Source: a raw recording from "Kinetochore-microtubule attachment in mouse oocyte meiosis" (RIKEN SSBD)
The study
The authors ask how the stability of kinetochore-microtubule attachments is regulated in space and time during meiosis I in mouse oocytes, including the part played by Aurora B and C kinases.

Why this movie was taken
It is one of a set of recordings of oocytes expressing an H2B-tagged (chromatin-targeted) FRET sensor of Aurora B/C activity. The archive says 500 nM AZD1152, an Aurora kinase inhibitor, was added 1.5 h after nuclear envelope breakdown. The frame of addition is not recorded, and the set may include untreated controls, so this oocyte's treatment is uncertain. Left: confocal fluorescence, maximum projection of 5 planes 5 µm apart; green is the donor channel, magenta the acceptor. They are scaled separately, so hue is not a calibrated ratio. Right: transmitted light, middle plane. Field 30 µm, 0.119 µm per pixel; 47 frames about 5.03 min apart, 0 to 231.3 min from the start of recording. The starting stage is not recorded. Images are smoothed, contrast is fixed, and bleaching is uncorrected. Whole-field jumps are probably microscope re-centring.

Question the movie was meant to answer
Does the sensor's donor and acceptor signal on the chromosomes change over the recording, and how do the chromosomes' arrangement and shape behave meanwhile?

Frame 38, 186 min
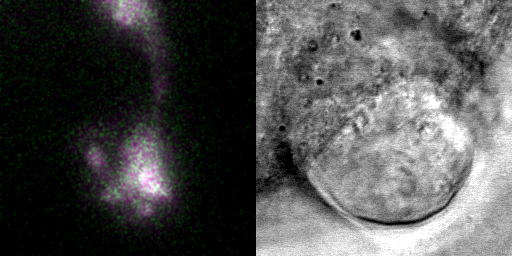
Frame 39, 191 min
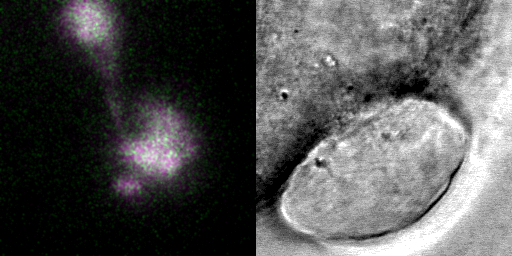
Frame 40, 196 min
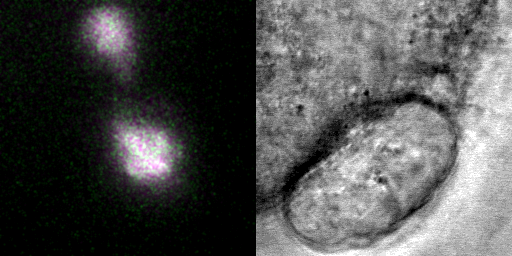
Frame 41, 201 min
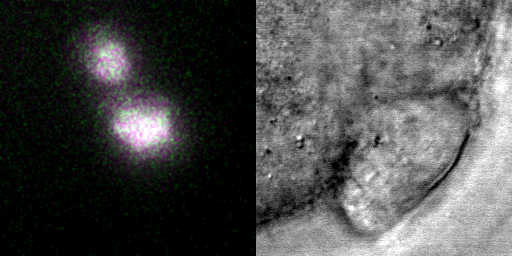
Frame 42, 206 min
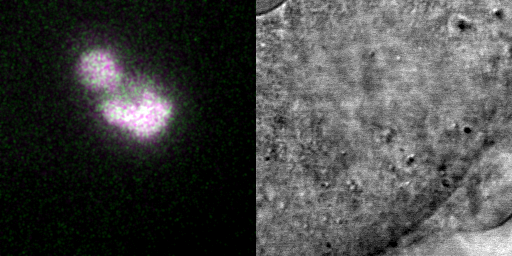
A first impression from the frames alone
Chromatin appears to leave the lobe before the lobe disappears, so it may be pulled back through an open neck. Seen: at 191-196 min the larger mass lies several micrometres inside the lobe. At 201 min the lobe still bulges, but the mass sits at or over the division boundary. At 206 min it is about 10 µm inside the cortex, while a clear lobe with no visible chromatin remains outside the cortex near the field edge. Inference: the notes favour regression of the whole polar body. This order of events also fits chromosomes being reeled back by a shortening bridge or spindle, leaving an anucleate lobe that later regresses or leaves the field. If so, chromatin retraction would be a cause or early step of failed cytokinesis rather than its result. Rotation, and comparing a projection with a single transmitted plane, could mimic this order.

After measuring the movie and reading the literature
Chromosomes return to egg while bulge remains
In two of four mouse egg cells filmed, chromosomes that had entered a budding polar body were back inside the egg while a bulge with no detectable chromosomes still stood; what moved them, and whether this made division fail, was not tested.

What cannot be shown comes first. These data do not establish that chromatin return came before the lobe began to fail, or caused it. There is no membrane or microtubule marker, no known control, and one frame every five minutes. In L20 the midplane lobe area fell from 251 to 172 um2 over 191-201 min, while the chromatin was still in the lobe or at its base. That area is affected by tilt, so neither order is secure.

What is seen is narrower. The oocyte attempts its first meiotic division: from 161 to 191 min a lobe pushes out, with a chromatin bridge through its neck. At 191-196 min the outer mass lies inside the outlined lobe. At 201 min it sits at the lobe base, where the septum looks interrupted by eye; a profile could not confirm this. At 206 min the mass is 10.6 um inside the cortex while a bulge about 7 um tall stands at the field edge. Its visible part holds no detectable chromatin: brightest smoothed pixel 10, against 256 and 358 for small chromatin pieces measured the same way. Total signal is conserved.

The state occurs in 2 of 4 oocytes. In L23, 1% of signal lies beyond the chord at 206 min while a 3.2 um dark bulge stands; it is flat in the field by 211-216 min. In L20 the flattening is never seen. L21 is weak: the fraction above the lobe base falls from 14% to 3% over 211-231 min under a standing lobe, but the centroid does not steadily withdraw. L25 does not show it.

Could the data's form have produced it? Five planes, 5 um apart, are projected against one transmitted plane, and the field jumps at 206 min. Rotation could bring a separate bleb into view in L20 (about 20%). Stable merging for 25 min and the L23 repeat make a hidden closed polar body unlikely.

The reeling mechanism is weakly supported. The masses do converge, from at least 16.7 um at 191 min to 8.5 um at 201 min. But the last step is mostly a joint inward shift of both masses, which fits flow through an open neck or recoil of a whole spindle as well.

The nearest work is PMC3937256: polar-body retraction after combined loss of Aurora B and C activity, likened there to AZD1152. Recession after spindle collapse has also been filmed (PMC6168559). What is left is a small detail: a chromatin-free bulge outlasting chromosome return. The source paper could not be found to read.

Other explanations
(a) Lobe or neck regresses first and chromatin follows: about 40% for being the causal order. For: midplane area is down 31% from 191 to 201 min with the mass still in the lobe or at its base. Against: lobe height changes little and the area varies with tilt.
(b) Chromatin is reeled in first by a shortening bridge or spindle and the furrow then fails: about 25%. For: masses converge from 191 min while the lobe is tall; the small part of L21 chromatin in the lobe draws out under a standing lobe. Against: the joint shift at 201-206 min, and nothing shows the furrow would otherwise have sealed. The remaining 35% is simultaneous or neither.
(c) Projection or rotation artefact, with chromatin in a closed lobe above or below the plane: about 7% for L20. For: planes 5 um apart projected against one transmitted plane, and a large field jump at 206 min. Against: the masses stay merged for 25 min and L23 repeats it with the cortex in view.
(d) A sealed polar body keeps some chromatin: about 5%. Against: conserved signal and a dark lobe. Limit: the lobe is cropped and some pixels are saturated.
(e) The 206 min lobe in L20 is a separate bleb or other cortex brought in by rotation: about 20%; not excluded.

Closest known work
Nearest: PMC3937256 (opened). Mouse oocytes with dominant-negative AURKC, which blocks both AURKB and AURKC, begin to extrude polar bodies, fail cytokinesis and retract them; the authors call this reminiscent of ZM447439 and AZD1152. Same: organism, stage, pathway, retraction. Differs: frames every 20 min, and the passages read do not order chromatin return against lobe loss. Left as new: only that a chromatin-free bulge outlasts chromatin return, in 2 of 4 oocytes.
PMC6168559 (opened): in four flavopiridol-treated mouse oocytes the spindle collapsed after protrusion began but before extrusion was complete, and in all four the protrusion receded. Same: internal collapse precedes lobe recession. Differs: Cdk1 inhibition; spindle rather than bridged chromatin.
PMC7571700 (opened): in C. elegans klp-18 oocytes, furrows pinch together, then regress and release chromosomes into the cytoplasm in 3 of 11. Same: chromosome return. Differs: species; furrow regression is described first.
PMC3878103 (opened): MKlp2 inhibition stops polar-body extrusion in mouse oocytes; no retraction in the passages read.
Not opened, seen only in searches: PMC4534787, a review of Aurora C.

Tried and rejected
Tests the strong claim needs that could not be run: timing of neck opening (membrane marker), the pulling structure (microtubule marker), a known untreated control, and full 3D position.
Septum-depth profile to time neck opening: too noisy even where the septum is plain by eye; not used. Midplane lobe area as a clock: non-monotonic; weak. The chord understates how far chromatin is inside the lobe because the septum bulges inward; common reference only. Inner-mass distances before 196 min are lower bounds because the field cuts the mass. L21 as a second clear repeat: rejected after measurement, since at most 14% of signal was in the lobe and the centroid did not steadily withdraw. Lobe outlines and shoulders are hand-read from images; jitter was simulated but not a second reader.

